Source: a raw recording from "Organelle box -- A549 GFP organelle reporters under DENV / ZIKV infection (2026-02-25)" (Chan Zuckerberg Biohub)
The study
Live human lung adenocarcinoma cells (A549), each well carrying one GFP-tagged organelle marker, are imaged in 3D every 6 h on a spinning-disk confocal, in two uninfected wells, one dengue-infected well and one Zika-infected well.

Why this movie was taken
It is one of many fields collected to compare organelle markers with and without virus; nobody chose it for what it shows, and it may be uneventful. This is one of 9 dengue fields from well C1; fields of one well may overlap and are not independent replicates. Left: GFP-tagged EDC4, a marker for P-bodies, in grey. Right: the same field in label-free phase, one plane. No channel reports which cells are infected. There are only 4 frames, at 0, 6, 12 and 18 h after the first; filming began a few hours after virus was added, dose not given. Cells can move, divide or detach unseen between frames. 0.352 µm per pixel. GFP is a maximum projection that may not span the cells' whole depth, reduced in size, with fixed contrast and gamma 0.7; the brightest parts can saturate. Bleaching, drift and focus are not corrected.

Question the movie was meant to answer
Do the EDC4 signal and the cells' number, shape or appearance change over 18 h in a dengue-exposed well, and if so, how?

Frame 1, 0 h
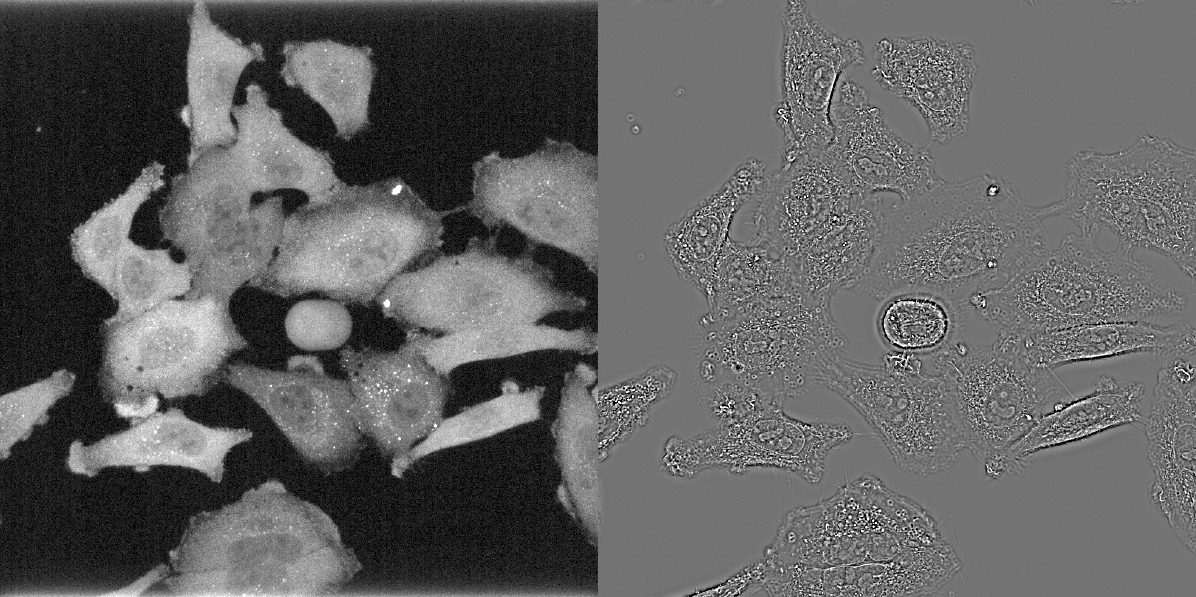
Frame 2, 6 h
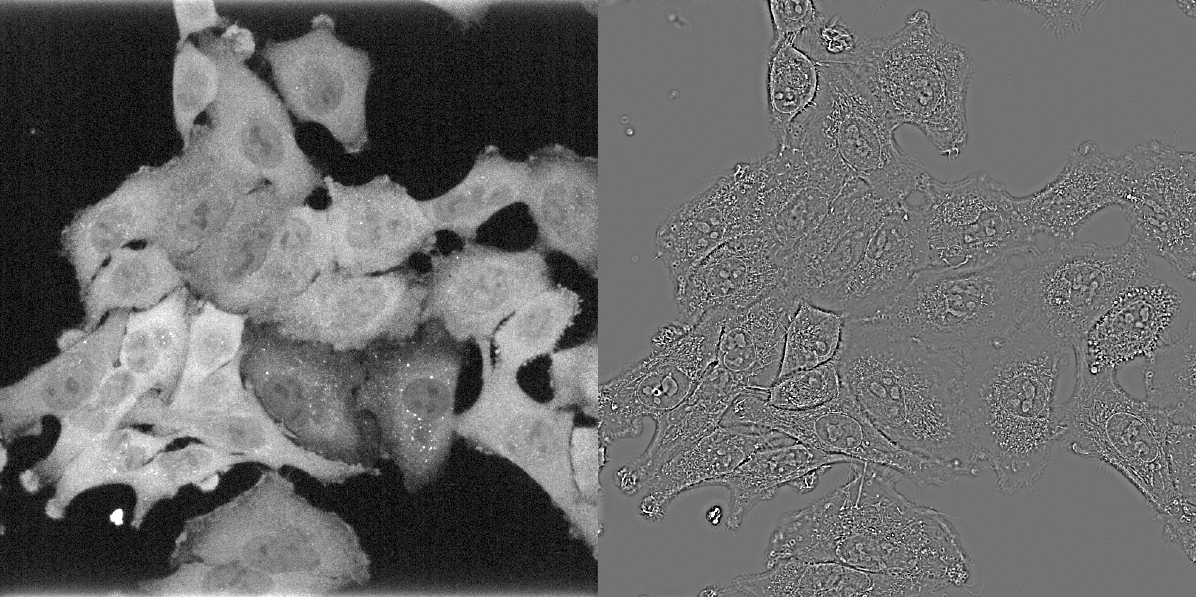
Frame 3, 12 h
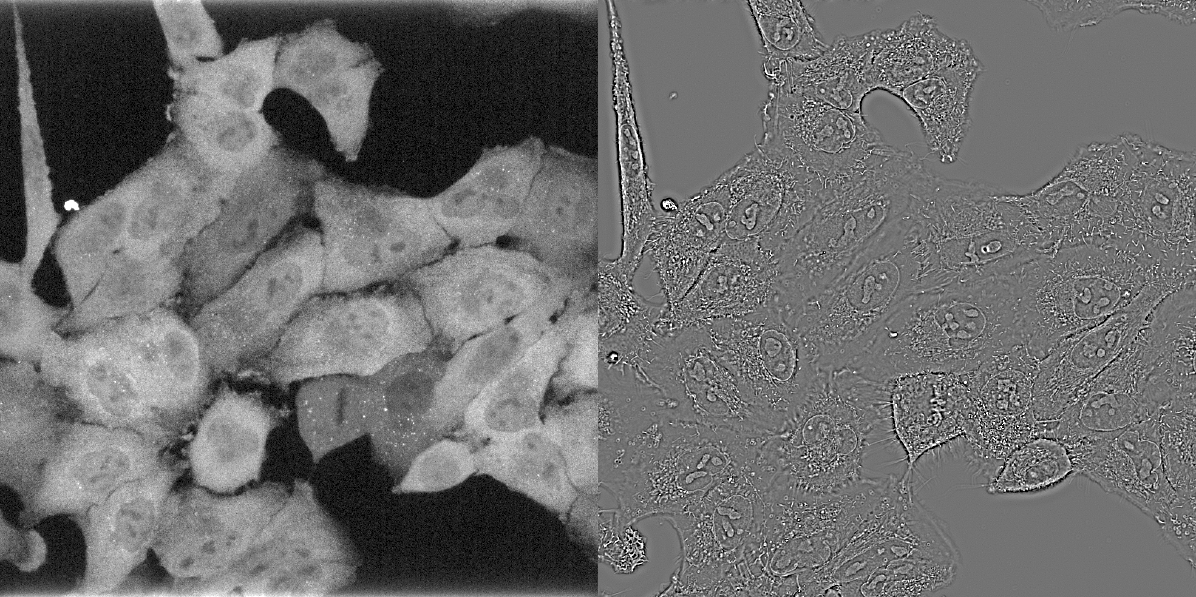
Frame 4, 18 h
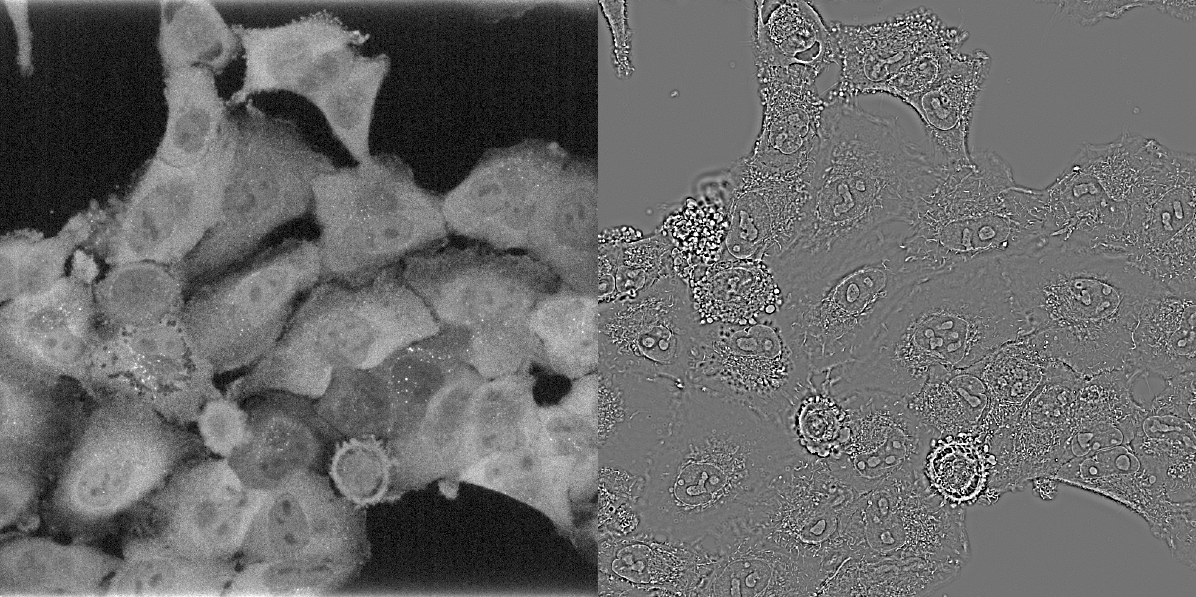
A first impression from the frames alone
Metaphase-like cell keeps bright EDC4 puncta. Seen: a straight bar excludes EDC4, the phase texture there is chromosome-like, no nuclear outline remains, and several bright EDC4 puncta persist. Known: P-bodies, including those marked by EDC4 (Hedls), are reported to disappear in mitosis (PMC3534667). Within this movie, the rounded, probably mitotic cell at 0 h has smooth EDC4. Inference: dissolution may be incomplete or delayed in this cell. Alternatively, the low diffuse pool may unmask remnants that a brighter cell would hide, or the puncta may be EDC4 assemblies that are not P-bodies. It is one cell at one time point.

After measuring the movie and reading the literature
Dividing cell keeps some bright EDC4 dots
A human lung cell caught with its chromosomes apparently lined up for division still holds several bright dots of the P-body protein EDC4, which were reported to vanish in dividing cells of another human line; 3 of the 8 dividing cells or pairs measured here clearly keep such dots, all three in the dengue-exposed well, and whether virus matters cannot be told.

The decisive tests could not be run: no second P-body protein, DNA dye, z-stack or minute-scale tracking was available. What follows is a counted observation with an inferred cause.

P-bodies are cytoplasmic granules of mRNA-decay proteins, EDC4 among them. In U2OS cells they were reported to disperse at mitosis: EDC4 (Hedls) bodies were undetectable in ten mitotic cells, and live GFP-Dcp1a bodies mostly vanished around nuclear envelope breakdown, occasionally minutes after (PMC3534667).

The observation holds. At 12 h the cell has a 3 by 13 µm bar with about half the flanking EDC4 signal, chromosome-like lumps in phase and no nuclear outline. Ten puncta exceed 5 SD; simulated noise gives none. With one fixed threshold six remain, 14.1 per 1000 µm2 against 15.4 in the interphase neighbour.

Of 8 mitotic cells or pairs measured in the main and five other movies, 3 clearly have puncta (6, 9 and 5), 2 have one or two, and 3 have none. All three clear cases are in dengue well C1; the uninfected and Zika wells gave 0 clear cases of 3. So neither dependence on virus nor independence from it is shown.

Partial loss is supported at one position, a corner of DENV_7: 20-24% of EDC4 signal in 36-38 puncta at 0 and 6 h, 3.5% in five puncta in a prometaphase-like cell at 12 h, and 20% again at 18 h. One lineage is inferred from position. The focal cell does not show loss relative to one of its two possible predecessors (13.3 per 1000 µm2).

Could the processing produce this? A maximum projection can stack a neighbour's puncta onto a cell, but 7 of 10 lie on the free side, and the DENV_7 corner cell stands alone. It can also miss puncta in tall rounded cells, so the zeros may be underestimates. A brighter diffuse pool is not the reason for the zeros: pasted puncta were recovered at 92.5-98.5%.

I conclude that dissolution is incomplete in some A549 cells (about 60%). The main rival, at about 25%, is that the foci are EDC4-GFP assemblies other than P-bodies.

The dataset has no paper. Fly syncytial embryos keep P-bodies through the cycle (PMC4773245). What is left as new is EDC4 foci beside an apparent metaphase plate in a human line, in one clear and one probable cell; I did not find it in print, in a limited search.

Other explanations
1) EDC4-GFP assemblies that are not canonical P-bodies: about 25%. For: one marker; EDC4 fragments can form P-body-like dots without LSM14A or DDX6 (PMC9987799). Against: puncta look like interphase ones, and most are lost at the DENV_7 corner. Untested.
2) Puncta of an overlapping neighbour, stacked by the projection: about 5% for the focal cell. Against: 7 of 10 lie on the free side; the DENV_7 corner cell at 12 h stands alone. Needs the z-stack.
3) Not mitotic: under 3% for the focal cell; higher for the prometaphase-like and rounded cells.
4) Low diffuse pool unmasks remnants: not the main cause. Pasted puncta were recovered at 92.5-98.5% in four brighter mitotic cells; the DENV_7 flattened cell is brighter (median 44.6) yet has 9. Depth or limited projection range could still hide puncta in tall rounded cells; the pasting does not model this.
5) Virus-related delay: cannot be excluded. All 3 clear cases are in the dengue well; the only uninfected case is weak (2 fixed, 4 adaptive). Infection per cell is unknown; C1 fields may overlap and are not replicates.
6) Dissolution still under way: possible for prometaphase-like cells, less so with a formed plate.

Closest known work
PMC3534667 (opened), nearest: in U2OS, Dcp1a, Dcp1b, Dcp2 and Hedls (EDC4) dispersed in mitosis; Hedls bodies not detectable in 10 mitotic cells; live GFP-Dcp1a bodies mostly disappeared during or minutes before nuclear envelope breakdown, occasionally some minutes after. Same: mitotic loss, occasionally late. Left as new: EDC4-GFP foci with an apparently formed metaphase plate, in A549, in one clear and one probable cell.
PMC4773245 (opened at the mitosis passages): in Drosophila syncytial embryos P-bodies are stable through the cell cycle while GW-bodies disassemble. Differs: fly embryo, other markers.
PMC3179929 (opened at passages): GW/P bodies at the centrosome in interphase; not mitotic persistence.
PMC9987799 (opened at passages): EDC4 fragments can form P-body-like dots without LSM14A or DDX6; no mitosis test seen there.
PMC13615683 (opened at passages): DYRK1B activity maintains P-body number; no mitotic persistence seen.
PMC4356155 (search opening only): GW foci vary with the cell cycle.

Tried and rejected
Noise and hot pixels: rejected for the focal cell. Saturation: 1 pixel there; 11 in the DENV_7 prometaphase-like cell, so its GFP fraction, and that of its saturated interphase states, is a lower bound. Brightness masking: rejected as main cause by pasting; depth not tested. Virus independence, which my first draft claimed, is withdrawn: it rested on one weak uninfected cell. Adaptive threshold made the focal cell look richer (10) than the fixed one (6); both are given. A first, badly placed mask of the DENV_7 corner included background and gave 14 puncta and 16.6%; the better-placed mask gave 36 and 24%; the drop to 3.5% holds with either. Negative peaks at 5 SD, an error check, were 1 each in main 0 h right dim cell, uninfected2_2 6 h and late-dividing cell, and 6 in that misplaced mask. Fate of the focal cell: three dim cells at 18 h (2, 0 and 12 puncta) cannot be identified over 6 h. If the first two were daughters, foci fell rather than were inherited. Checks returned nothing because the search quota was used up.

